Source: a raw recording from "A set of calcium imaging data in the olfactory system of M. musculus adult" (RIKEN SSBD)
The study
In vivo two-photon GCaMP imaging of the olfactory system in living adult mice, comparing activity under different nasal airflow (natural breathing, artificial sniffing, continuous flow) and with odors at several dilutions.

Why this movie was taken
It is one of a series testing benzaldehyde and ethyl hexanoate mixtures under periodic or continuous airflow. Here the label reads as mixture 'EHXbz' at 1:10000 (proportions unknown) with continuous airflow in place of sniff pulses; the odor itself may be pulsed. The signal is thought to come from mitral/tufted cell dendrites in glomeruli (inferred). GCaMP variant is not recorded. Both panels show the same 509 x 24 µm strip. Top: gray fluorescence, lightly smoothed. Bottom: dF/F against the mean of 41-46 s, blurred; black no change, red +30%, yellow +80%, white +150% or more, blue -25%, cyan -50%. 188 frames, 0.106 s apart, each the mean of 3 scans, cover 41.0-60.8 s of a 315 s recording. Stimulus times are not recorded; the first of six presentations is inferred at about 48 s from other sampled trials, so it is uncertain here. No motion or bleaching correction.

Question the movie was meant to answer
Does fluorescence in this strip change around the presumed odor presentation under continuous airflow, and if so where, when and in which direction?

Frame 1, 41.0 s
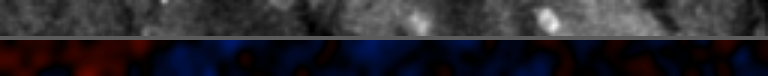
The strip crosses the olfactory bulb's input layer, where mitral and tufted cells probably supply the GCaMP signal through apical dendrites branching inside glomeruli. Each glomerulus collects axons from sensory neurons that share one odorant receptor. Their glutamate depolarises the dendritic tufts, calcium enters and GCaMP brightens, while periglomerular and granule cells feed inhibition back, so an odor can raise calcium in some glomeruli and lower it in others. Sensory neurons can also respond to airflow itself, and sniffing normally packages input into pulses. Steady flow removes that packaging, so the experiment asks how the benzaldehyde and ethyl hexanoate mixture is represented without it.

For now the circuit appears to be at rest, before the presumed odor. Broad, mottled patches of resting fluorescence fit dendritic neuropil, two compact bright spots may be tufted or other juxtaglomerular cell bodies, and dark gaps are probably vessels or borders between glomeruli. One end of the strip sits modestly above its 41-46 s mean and much of the rest is slightly below it. Spontaneous calcium activity could produce this, but so could noise or slight tissue movement, and since this frame belongs to the baseline, it cannot count as an odor response.

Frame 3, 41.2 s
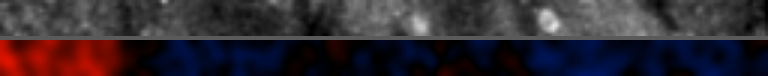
One glomerulus-sized territory at the end of the strip is becoming active without odor, probably through a spontaneous burst shared by its mitral and tufted cells. Its calcium signal climbs over two successive frames, about 0.2 s, from slightly above its mean to nearly +20% across the territory and about +25% in its brightest patches. The rise spans roughly 80 µm and stops near a dark gap, as expected if one glomerulus's dendrites rise together while its neighbours do not. In other recordings, external tufted cells burst intrinsically, and gap junctions and glutamate spillover synchronise the tufts within a glomerulus. Sensory neurons driven by airflow could also trigger it.

The steady, bounded build-up makes the noise suggested earlier less likely here, and the bright cell bodies hardly shift, which argues against sideways movement, though not against a small focus change. The rest of the strip only flickers near or slightly below its mean, so lateral inhibition cannot be claimed.

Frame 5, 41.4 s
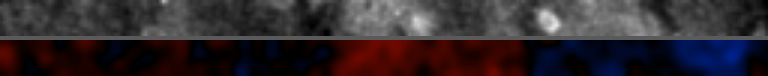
Activity has moved from one glomerular territory to another, still before the presumed odor. The end territory's burst is over: its calcium signal falls from nearly +20% to about half that in one frame, then nearly to its mean. Its dendrites have probably stopped firing and are clearing calcium. A fall this fast fits a brief burst and a quick indicator, but leaves a focus change possible.

Meanwhile the central territory goes from its mean to about +11% on the side near the dark gap and about +7% on the other, within one frame. It spans about 130 µm, from the gap to just short of the brighter cell body; its two halves rise and fall together, so it behaves as one unit, though its width could still hold more than one glomerulus. The tissue between the two territories barely rises, which argues against a wave spreading through the neuropil. More likely, each glomerulus bursts on its own schedule or receives separate airflow-driven input.

The opposite end dips further below its mean. Inhibition could do this, but it was already low, so the link is unproven.

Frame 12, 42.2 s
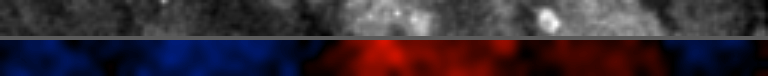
Glomerular territories keep taking turns without odor, and the central one now bursts again. Its first burst ended by about 41.6 s, its calcium signal sat near -5 to -7% at 41.8-42.0 s, and then it climbed within about 0.2 s to roughly +12 to 16%, strongest on the side nearer the dark gap. Its mitral and tufted dendrites probably fired a second synchronised burst about 0.8 s after the first; one repeat cannot establish a rhythm.

While the centre was low, the far-end territory that had dipped rose briefly to about +10%, followed by the neighbour between it and the bright cell body. That neighbour stays mildly raised, so the two territories have separate timing that can overlap. The opposite side now lies about 5 to 8% below its mean, which could reflect quieter tufts rather than active inhibition.

Fine bright points sharpen in the centre as it brightens. Active dendrites are the likelier reason, since the brighter cell body next door stays within about 0.3 µm of its usual place, but a small focus shift is not excluded.

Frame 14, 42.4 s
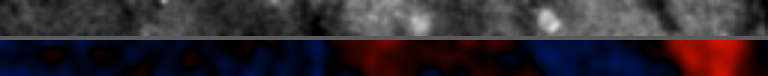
The glomerular territory at the far end, which dipped and then rose briefly earlier, now fires another burst without odor. Its mitral and tufted dendrites go from slightly below their mean to about +8%, then about +19%, over two frames. The rise fills about 50 µm and stops along the slanted dark gap, as expected if one glomerulus's tufts are recruited together.

The central burst is meanwhile decaying, to about +6% or less within 0.2 s. The neighbour across the gap loses its mild elevation and slips about 5% below its mean. Lateral inhibition from the active glomerulus could contribute, but the neighbour may simply be ending its own burst, and its decline begins in the same frame as the far-end rise.

Such opposite changes on either side of one gap are hard to explain by a uniform focus shift, so local activity gains some support. The quiet opposite side drifts back toward its mean, which suggests its earlier dip was not sustained inhibition.

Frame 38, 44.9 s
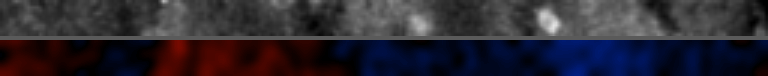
After a lull, the glomerular network becomes active again before the presumed odor, and the largest swing is in the territory beyond the brighter cell body. The far-end glomerulus's burst is over within about 0.3 s, falling from nearly +20% to slightly below its mean. As it ends, the opposite-end territory that fired first rises to about +9%, then subsides. Apart from a brief rise to +8% between the first end and the centre at 43.4 s, most dendrites stay near their means until about 44.1 s, so bursting is not continuous.

At 44.2 s the territory beyond the brighter cell body rises to about +12%, then falls to about -15% by 44.7 s, the deepest dip so far in the strip. The central and far-end territories rise only modestly meanwhile, by about 5 and 9%. By 44.9 s they have dropped, and the tissue between the first-end and central territories reaches about +8% across roughly 110 µm, so its tufts are probably recruited briefly.

The dip could be inhibition from active neighbours or a pause after the territory's own burst. Territories on either side of a gap do not rise and fall in a fixed relation, which favours separate activity over one strip-wide tilt.

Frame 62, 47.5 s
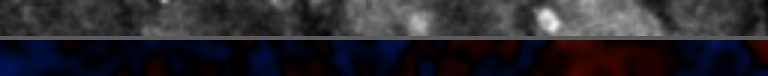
The glomerular layer keeps fluctuating at its pre-odor level, and no response attributable to odor has appeared by 47.5 s. The territory beside the brighter cell body, low at 44.9 s, jumps to about +13% at 45.6 s. By 46.2 s it has fallen about 6% below its mean; the first-end territory gains about the same amount, and the central one reaches +14% at 46.3 s. These fade by 46.6 s, while the territory beside the cell body dips to about -12% at 46.5 s and returns to about +5% by 47.5 s.

Tuft activity in separately driven glomeruli, with or without inhibition by local interneurons, could produce this. Across the record so far each territory rises and falls as a unit, yet hardly in step with any other, either together or in opposition. A tilt of the tissue would tie the two sides together, so it is a weak explanation; the central cell body brightens with its own territory, as a neuron driven with that glomerulus would. These changes are still small, and an odor response should exceed about 20% or outlast such brief swings.

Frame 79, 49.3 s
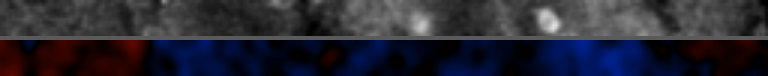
The glomerular layer carries on with the same small, brief fluctuations, and no odor response stands out by 49.3 s, more than a second past the presumed onset. The territory beside the brighter cell body rises to about +9% at 48.1 s, drops to about -10% by 48.5 s, returns to +9% at 48.8 s and is again near -9% at 49.3 s, so its dips are not sustained inhibition. The first-end territory rises to about +9% at 49.1 s and ends near +4%, well within its pre-odor range.

Across the slanted gap, the far-end glomerulus sits about 7 to 9% low when its neighbour rises, at 48.1 and 48.8 s, and recovers as the neighbour falls. Reciprocal inhibition could do this, but over the whole pre-odor record the two are only weakly opposed. The brighter cell body brightens and dims with the neighbour, as a cell belonging to that glomerulus would, and its position changes by less than about 0.5 µm, so sideways movement is an unlikely cause; a local focus change is not fully excluded.

The odor may be arriving later than inferred, or these glomeruli may respond weakly to this dilution.

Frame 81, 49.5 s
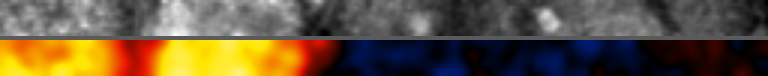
Two neighbouring glomerular territories now respond strongly, very probably to the odor, so my suggestion that these glomeruli might respond only weakly no longer holds for this side. The roughly 110 µm territory between the first end and the central gap leads by a frame at most, going from just below its mean to about +25% by 49.4 s and about +80% by 49.5 s. The first-end territory is still near +9% at 49.4 s, then leaps to about +70%. Receptor neurons are probably driving the mitral and tufted dendrites of each. Their half-rises differ by less than 0.1 s, too little at this frame rate to separate receptor sensitivity from odor access.

The rise far exceeds the earlier swings, while the cell bodies and gaps hardly change, so movement cannot explain it. The weaker rise along their shared border suggests two glomeruli rather than one.

Beyond the central gap, glomeruli stay within a few percent of their means, so there is selectivity but no demonstrated lateral inhibition. The onset near 49.4 s fits a delayed delivery or a late inferred stimulus time.

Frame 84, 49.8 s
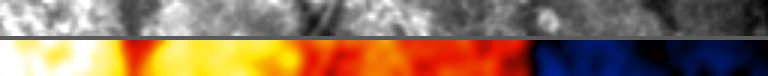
The odor response now recruits the central territory, so part of the selectivity I noted at 49.5 s was only a difference in latency. Its mitral and tufted dendrites go from just below their mean to about +5 to 7% at 49.6 s, then +35 to 45% by 49.8 s, some 0.2 s behind the two glomeruli that began at 49.4-49.5 s. Fine bright processes emerge near the central gap, probably calcium-filled dendrites. Weaker or later receptor drive could explain the delay, as could excitation relayed through local circuits.

The first-end glomerulus, which started no sooner than the leader, overtakes it, reaching about +130% at 49.6 s and about +145% or more at 49.7 s, while the leader tops out near +110% and has slipped to about +93% by 49.8 s. Latency and strength therefore do not rank together, which complicates a simple sensitivity explanation.

Activation stops abruptly at the brighter cell body. Beyond it, both territories slip to about -6 to -8%, as lateral inhibition might produce, but this lies within their pre-odor range.

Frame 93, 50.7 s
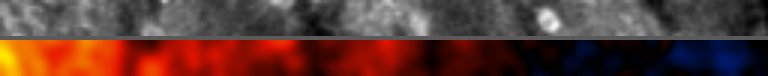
The odor response comes in two waves before it declines. The first-end glomerulus falls from about +145% at 49.7 s to +109% at 50.0 s and returns to +144% at 50.2 s; the early leader falls from +110% to about +81% at 49.9 s and is back at +110% at 50.2 s. The central territory does the same later: it peaks at 49.8-49.9 s near +50%, drops to about +16% by 50.2 s, and peaks again near +36% at 50.5 s. Each wave thus reaches the centre about 0.2 to 0.3 s after the stronger two, which makes its trough fall on their second peak. A delayed relay or slower receptor drive would give this offset without needing one glomerulus to silence another, though local inhibition could also carve the troughs. The waves are about 0.6 s apart, so pulsed delivery, residual airflow rhythm or a circuit rhythm could set them.

By 50.7 s the first end has dropped to about +48% and the leader to +21%, so the stronger glomerulus also stays active longest. Receptor drive has probably weakened through odor clearance, adaptation or presynaptic inhibition. Beyond the brighter cell body, tissue stays within about 8% of its mean, and the far end is 5 to 10% low, so sustained lateral inhibition is not established.

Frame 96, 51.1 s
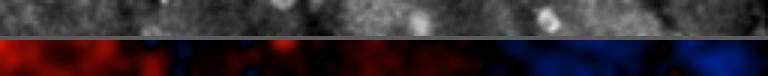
The odor response is nearly over, and the mitral and tufted dendrites are clearing their remaining calcium. The early leader reaches about +2% by 51.1 s, about 1.7 s after it began responding. The first-end glomerulus still holds about +12%, down from roughly +48% at 50.7 s. Its steepest fall has passed, as expected once strong receptor drive has ended, although weak residual firing could also keep it raised. The central territory, never as strongly driven, is down to about +5% or less.

Two compact bright structures, one at each side of the early leader's territory, stay about 15% raised while the neuropil between them returns to its mean. They may be juxtaglomerular cell bodies, which often clear calcium more slowly than fine dendrites.

Beyond the brighter cell body, tissue that hovered around its mean drops to about -6% at 51.1 s, and the far end reaches about -9%. Delayed inhibition is possible, but both dips are within or close to the pre-odor range.

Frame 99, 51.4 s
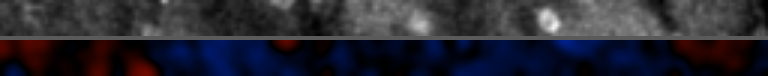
The odor response has now ended in all three recruited territories, and the layer is back to fluctuations of its pre-odor size. The first-end glomerulus drops from about +12% to +5% within 0.1 s, then stays patchy near +3%, so little residual firing is likely in its tufts. The early leader slips to about -5% from 51.3 s and the central territory ends about 3% below its mean. Inhibition or afterhyperpolarisation outlasting the excitation could produce this undershoot, but it is too small and too brief so far to separate from the ordinary swings.

The far-end glomerulus recovers from about -9% to +3% by 51.3 s, while the territory beyond the brighter cell body dips to about -10% at 51.2-51.3 s and recovers to -4%. The two do not stay low together, which weakens the delayed inhibition I considered at 51.1 s.

The compact structure between the first-end glomerulus and the leader stays about 10% raised as nearby neuropil dips, consistent with slower calcium clearance in a cell body; the other is fading.

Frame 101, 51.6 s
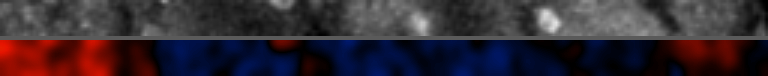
The first-end glomerulus reactivates just after its odor response faded. Its calcium signal stays patchy, near +4%, until 51.5 s, then climbs across about 75 µm to roughly +18% in one frame, with patches near +26%. The rise weakens sharply at the dark gap beside the leader, as expected if the tufts of one glomerulus fire together.

Its size and extent match the spontaneous rise at 41.2 s, so the mitral and tufted cells may simply have resumed bursting. Residual odor or a late airflow-driven input could also re-excite them. The early leader stays at about -5%, so any such input must favour this glomerulus. Bright points brighten within the territory, as active dendrites would, while the distant cell bodies change little.

I called the response over in all three territories at 51.4 s; for this one that may have been premature. The far-end glomerulus is only mildly raised, at about +8%.

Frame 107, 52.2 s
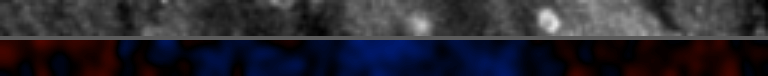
The first-end glomerulus fires a second, smaller response, then falls quiet. Its calcium signal grows to about +28% at 51.7 s and +36% at 51.8 s, with patches near +50%, holds near +31% at 51.9 s, then falls to roughly +18% at 52.0 s and +3% by 52.2 s. That is twice the spontaneous rise at 41.2 s, so my 51.6 s comparison with it no longer holds. The mitral and tufted dendrites were probably re-excited together for a few tenths of a second, then cleared their calcium.

Lingering odor, an odor-offset response or rebound after inhibition could drive it, as could an unusually strong spontaneous burst; one event cannot separate these. Bright points sharpen and fade with the signal, but the distant cell bodies barely change, so focus shift alone is unlikely.

The early leader, slightly below its mean already, does not join, so the drive stays within one glomerulus. The far-end glomerulus dips to about -7% at 51.9 s and recovers by 52.2 s, an ordinary swing that gives no firm evidence of lateral inhibition.

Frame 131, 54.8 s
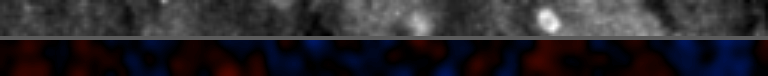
The glomerular layer has settled back to small, brief fluctuations, with no second odor response. The first-end glomerulus stays quiet: it is near its mean at 52.6 s, reaches only about +6% at 53.1 s, and is back at its mean by 53.5 s. That is far below its pre-odor rise at 41.2 s and its reactivation at 51.8 s, so it gives no sign of renewed bursting, and the cause of the 51.8 s event remains open.

The early leader stays slightly low for a while. Between 51.3 and 53.7 s it averages about -4%, whereas before the odor no stretch of 1.5 s averaged below about -1%; it touches its mean at 53.8-53.9 s, dips to about -7% at 54.7 s and returns to its mean by 54.8 s. Afterhyperpolarisation or inhibition outlasting the strong response could do this, but the central territory is also a few percent low for part of that time, so a small drop in the shared baseline is possible.

The central territory recovers from about -8% to near its mean by 52.6 s. The far-end glomerulus and the territory beyond the brighter cell body swing within roughly -9 to +6%, their pre-odor range.

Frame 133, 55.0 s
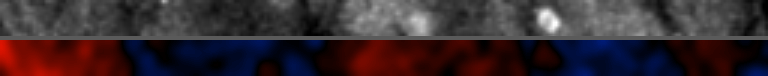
The first-end glomerulus becomes active again, more than three seconds after its main odor response faded. Its calcium signal climbs over two frames, from near its mean to about +15% across roughly 80 µm, and to nearly +25% in its brightest patches. Its mitral and tufted dendrites have probably entered another shared burst, since the rise again stops near the dark gap. This matches the rise at 41.2 s, before any odor, which favours spontaneous or airflow-driven bursting over lingering odor for this event.

The early leader stays out, slipping to about -3%. The central territory rises with the first end, to about +5 to 10%, while the tissue beyond the brighter cell body falls from its mean to about -6% and the far-end glomerulus recovers from a similar dip. Local inhibition could separate these neighbours, but independent activity in each glomerulus would look the same, and the changes match the pre-odor swings. None of this reaches odor-response size.

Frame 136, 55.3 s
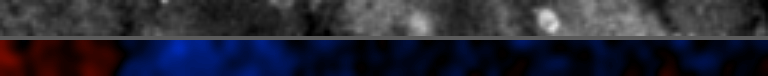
The first-end glomerulus is ending its burst while the neighbouring early leader sinks further below its mean. The first end peaks at about +20% at 55.1 s, slips to +14%, then halves to roughly +6% by 55.3 s, so its mitral and tufted dendrites have probably stopped firing together and are clearing calcium. This brevity again fits spontaneous or airflow-driven bursting.

The leader goes from about -4% to -10% across its whole territory, its deepest dip so far. Lateral inhibition from the active neighbour could quiet its tufts, but the steepest drop comes as that neighbour fades, so only a delayed effect would fit.

The central and far-end territories, both raised by about 10% at 55.1 s, also drop to slightly below their means by 55.3 s, while the tissue beyond the brighter cell body hardly changes. Four territories falling together suggests lost shared input, a focus change or coincident burst ends. The brighter cell body keeps its position to within about 0.4 µm, so sideways movement is not the likely cause.

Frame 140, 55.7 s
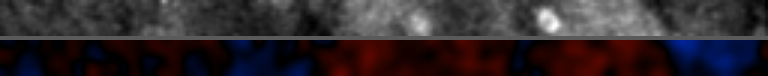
The glomerular layer shifts its modest activity from the first end to the centre, while the early leader comes out of its dip. The first-end glomerulus reaches its mean by 55.4 s, so its tufts have probably stopped bursting. The leader bottoms at about -12% at 55.4 s, is still -9% at 55.5 s, then climbs to near its mean by 55.7 s. Delayed inhibition from the first end could outlast that burst by about 0.2 s, but a brief fall in the leader's own tuft activity would look the same.

The central territory rises to about +7% by 55.6 s and holds there, and the tissue beyond the brighter cell body joins at 55.7 s at a similar level. The far-end glomerulus was already at -6% at 55.4 s and stays about 7% low, so its dip starts before that neighbour's rise and cannot be caused by it. Shared input lost across the strip, suggested at 55.3 s, now looks less likely because the territories diverge so quickly. Apart from the leader's dip, which is a little deeper than any before the odor, these changes remain within the pre-odor range.

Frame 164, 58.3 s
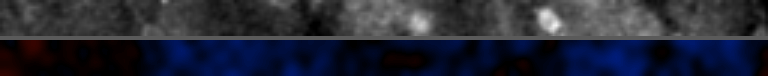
The glomerular layer stays in its pre-odor mode, with no second odor response by 58.3 s. The first-end and far-end glomeruli rise together to about +7% at 56.1 s, but then separate: the first end is at +7 to 9% until 56.4 s while the far end drops, and the far end alone reaches about +12% at 56.8-56.9 s. Shared airflow-driven input could have paired them once, but they do not keep a common rhythm. The central territory rises to about +9% at 56.4 s and again at 57.4 s, probably two small bursts of its tufts, and is back near its mean by 57.7 s.

As the second burst ends, the territory beyond the brighter cell body sinks to about -14% at 57.9 s, matching its -15% dip at 44.7 s before any odor, then partly recovers by 58.3 s. Delayed inhibition from the centre could silence its dendrites. The brighter cell body dims slightly with it, as one of that glomerulus's own cells might, so this cannot by itself separate activity from a local focus change.

Most of the strip ends about 2 to 8% low while the first end stays at its mean. Quieter tufts could explain this, as could uncorrected bleaching.

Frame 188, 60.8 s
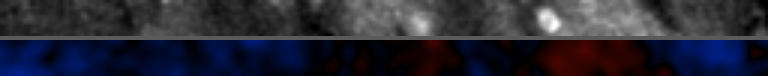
The glomerular layer ends the recording in its pre-odor mode, with small rises passing between territories and no second odor response. The early leader sinks to about -12% at 58.7 s, then returns slightly above its mean by 59.1 s, so its tufts are not continuously suppressed. Over the last 2.7 s, however, every territory except the centre averages about 3 to 5% low, so slow bleaching or quieter tufts remain possible.

The territory beyond the brighter cell body is about -9 to -12% at 58.9-59.2 s, jumps to roughly +13% at 59.4 s, falls back by 60.0 s as the central territory reaches about +7%, and rises again to about +5% by 60.8 s. Separate tuft bursts or mutual inhibition could produce this. The brighter cell body brightens by about 20% with the jump, as it would if it belonged to that glomerulus.

Overall, two episodes clearly exceed these swings: the one beginning near 49.4 s, with strong excitation in two territories and weaker, later excitation in the centre, probably odor-driven; and the first-end glomerulus's brief reactivation at 51.6-52.0 s. No odor-linked suppression beyond the responding territories is established.

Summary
In the olfactory bulb, sensory neurons sharing one receptor converge on a glomerulus and excite mitral and tufted dendrites, the probable source of this GCaMP signal, while local interneurons feed back inhibition. Before about 49.3 s, five sharply bounded territories showed only brief swings, up to about +19% and down to -15%. Each varied as a unit and almost independently of the others, which fits local spontaneous or airflow-driven activity better than tissue movement.

Near 49.4 s, the territory between the first end and the central gap (the "early leader") and the first-end glomerulus began a strong response within one frame of each other. The leader reached about +110%, the first end about +145% or more, near the display's ceiling. The central territory followed about 0.2 s later, reaching +35 to 50%. All three responded in two waves about 0.6 s apart, the central ones lagging the others by 0.2 to 0.3 s. Receptor drive then probably weakened, the dendrites cleared calcium, and all three were near their means by 51.4 s.

The first-end glomerulus alone reactivated, to about +36%, at 51.6-52.0 s. The leader stayed about 4% low for roughly two seconds. Otherwise the layer kept fluctuating at its pre-odor size until 60.8 s.

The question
Largely answered. Fluorescence clearly rises, starting near 49.4 s, in the first-end, early-leader and central territories (49.4-50.9 s). Beyond the brighter cell body, the two remaining territories stay within about 10% of their means; the far end is about 5% low through the response, but it was often that low without odor, so no odor-linked decrease is established there.

The onset comes about 1.4 s after the inferred presentation and stimulus times are not recorded. However, three companion trials of the same strip show the same three territories responding in the same arrangement at 48.7-48.8 s, which makes an odor response much the likeliest reading and suggests later delivery here. Detector offset was not subtracted, so true changes are larger than stated and comparisons between dim and bright territories are only approximate. The companions under periodic airflow carry a regular fluctuation near the 0.6 s sniff period before the odor, largely absent here, and in them the territory beyond the cell body drops during the response, by about 11 to 19% on average. Airflow may therefore shape suppression, but single trials cannot settle it, and without single odors the mixture's contribution is unknown.

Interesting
1. The response is double: two waves about 0.6 s apart, with the centre about 0.2 to 0.3 s behind in each. The companion trials show paired waves too, under periodic and continuous flow. The timing is fairly sure, its cause unknown: pulsed delivery, leftover airflow rhythm or a circuit rhythm, with slower receptor drive or a relay delaying the centre. Recording odor and flow at the nose, and imaging receptor axons alongside, would separate these. The leader's head start over the first end is under one frame and nearly vanishes in the companions, so it should not be read as a fixed order.

2. The first-end glomerulus reactivates at 51.6 s without the leader. Odor offset, rebound, lingering odor or a large spontaneous burst could cause it; odor-offset responses and rebound firing are known in juxtaglomerular cells (PMC3578271). The other continuous-flow trial shows repeated smaller reactivations of this glomerulus (up to about 24%), while the periodic trials show almost none. This hints that steady flow permits them. Varying odor duration while measuring odor at the nose should shift an offset response but not a spontaneous burst.

3. Neighbouring territories fluctuate without odor, sometimes in opposition, as at 42.4 s. Over the whole record they are nearly uncorrelated, each with sharp borders, and the bright cell bodies brighten with their own territory. This points to independent glomerular activity rather than tilt or fixed reciprocal inhibition; strong lateral inhibition is reported to be scarce among mitral and tufted cells (PMC6367436). A local focus change is not fully excluded. A calcium-insensitive second fluorophore with a breathing record would test that, and blocking GABA receptors would test inhibition.

